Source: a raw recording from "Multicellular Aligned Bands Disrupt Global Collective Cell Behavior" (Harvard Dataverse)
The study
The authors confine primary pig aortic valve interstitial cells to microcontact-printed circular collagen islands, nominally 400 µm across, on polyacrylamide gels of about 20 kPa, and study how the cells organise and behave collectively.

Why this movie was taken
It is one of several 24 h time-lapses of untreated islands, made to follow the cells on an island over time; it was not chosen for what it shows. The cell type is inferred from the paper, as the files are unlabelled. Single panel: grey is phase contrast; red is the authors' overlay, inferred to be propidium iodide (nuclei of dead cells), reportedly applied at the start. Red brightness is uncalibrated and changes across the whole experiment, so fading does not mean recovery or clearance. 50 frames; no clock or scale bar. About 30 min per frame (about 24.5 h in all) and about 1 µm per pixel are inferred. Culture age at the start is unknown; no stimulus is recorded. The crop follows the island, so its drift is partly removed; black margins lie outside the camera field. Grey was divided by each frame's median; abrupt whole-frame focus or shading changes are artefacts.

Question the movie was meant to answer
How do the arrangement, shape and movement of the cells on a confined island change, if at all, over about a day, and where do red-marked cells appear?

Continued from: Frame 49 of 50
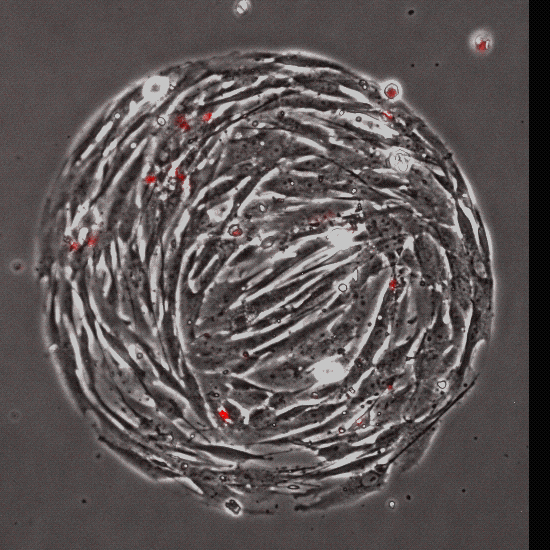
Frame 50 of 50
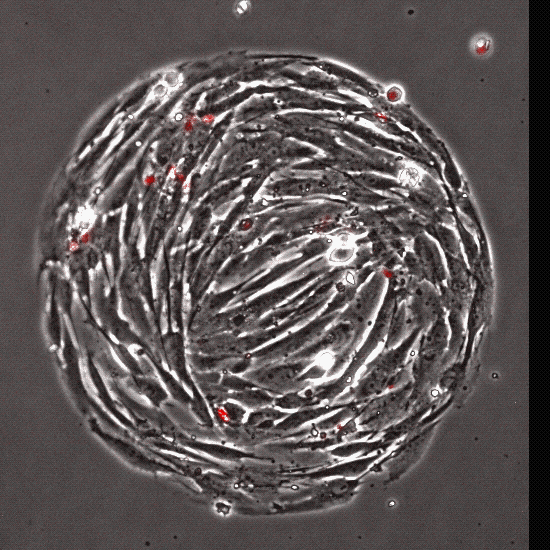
The sheet ends the day still dividing within an established pattern. The upper-left rim sphere splits into two joined bodies, confirming it as mitotic. The bright body at the upper end of the oblique band becomes two unequal lobes set across the band, probably daughters, so division need not follow neighbour alignment. Right of lower centre, the rounded cell tightens into a smaller sphere with a tapered process, and a left-rim cell brightens and thickens.

The compact, granular upper-right body moves about 20 µm clockwise without spreading. It traces back to the remnant left where the rim pair collapsed, not to the cell that rounded over the upper right, so it is probably loose or dying material carried by the sheet.

Markers shift about 20 µm or less in opposing directions, and no clearly new propidium iodide spot appears. Over the day, then, living cells keep drifting clockwise, mostly on the left and top, while rim alignment and the oblique band hold their direction and two turns persist. Cells stream through this pattern without turning it. Marked signal mostly tracks old or loose bodies, with a few probable new deaths at the rim.

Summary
Presumed valve interstitial cells, held on a collagen circle, behave as a crowded, living sheet. Elongated cells lie along the rim, probably because the adhesive edge restricts spreading, and this order must break inside. At 0 h, slender rim cells surround broader, flatter inner ones that already lie obliquely. By about 8.5 h (frame 18) many inner cells are narrower and more parallel. An oblique band between two sharp turns is clear by 15.5 h (frame 32) and lasts to 24.5 h, although the turns shift and change sharpness; the left one finally extends toward the lower dead cell.

Beneath this stable pattern the cells are busy. Living cells drift slowly clockwise all day, mainly over the left and top, with opposing local streams on the right and in the core, presumably by actomyosin-driven crawling. They round, split and usually respread within 0.5-1 h, with many divisions around 5.5-10.5 h (frames 12-22) and more to the end. Presumed propidium iodide signal mostly follows cells dead from the start. A left-rim sphere probably dies at 15.5-16 h (frames 32-33), and a rim pair probably breaks down around 21 h as loose marked bodies appear.

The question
The movie answers this partly. Arrangement and shape are clearest: rim alignment persists while broad inner cells give way to a slender, parallel band between two turns (frames 1, 18, 43, 50). The band's direction changes by only about 10 degrees, so cells stream through the pattern rather than turning it. Movement is slow but biased: net flow of the sheet is clockwise between nearly all successive frames, about 2 µm/h averaged over the island and at least 100 µm in total along the left, but close to zero on parts of the right. It is therefore not rigid rotation. Dead markers often lag behind or oppose this flow (frames 12-20, 38-43), so they understate it. Two other untreated islands lack this sustained bias, so it may be particular to this one.

About eleven marked spots exist at the start, clustered at the upper left, with others at the rim and inside. Later positions mostly reflect transport or loose bodies (frames 43-50), but a diffuse upper-left spot is new at frame 26, and the left-rim sphere becomes marked before vanishing. The signal is undetectable around frames 22-25, so some deaths could be missed. One untreated island cannot establish typical behaviour.

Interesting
1. Division continues in a filled, fixed area as inner cells narrow. Crowding could drive the alignment, though contraction or maturation could too. Confidence is high for division and moderate for narrowing, because focus also changes; the link is a guess. Test: count labelled nuclei while blocking the cell cycle, and separately inhibit myosin.

2. Several cells divide along their former axis or respread along neighbours (frames 18, 22-24, 48-49), but the frame 50 pair lies across the band. Alignment may be inherited loosely. Confidence is moderate, as examples were not sampled systematically. Test: label chromatin and membranes, then compare division angles with local alignment, near and far from the turns.

3. Dead material stays on the sheet for a day while living cells move past it, and faint marked signal repeatedly stretches along a spindle beside the upper-central body (frames 8, 18, 27, 35). A living cell could be dragging or engulfing debris, or be damaged itself. Confidence is low. Test: confocal imaging with membrane and lysosome labels, with and without phagocytosis inhibitors.

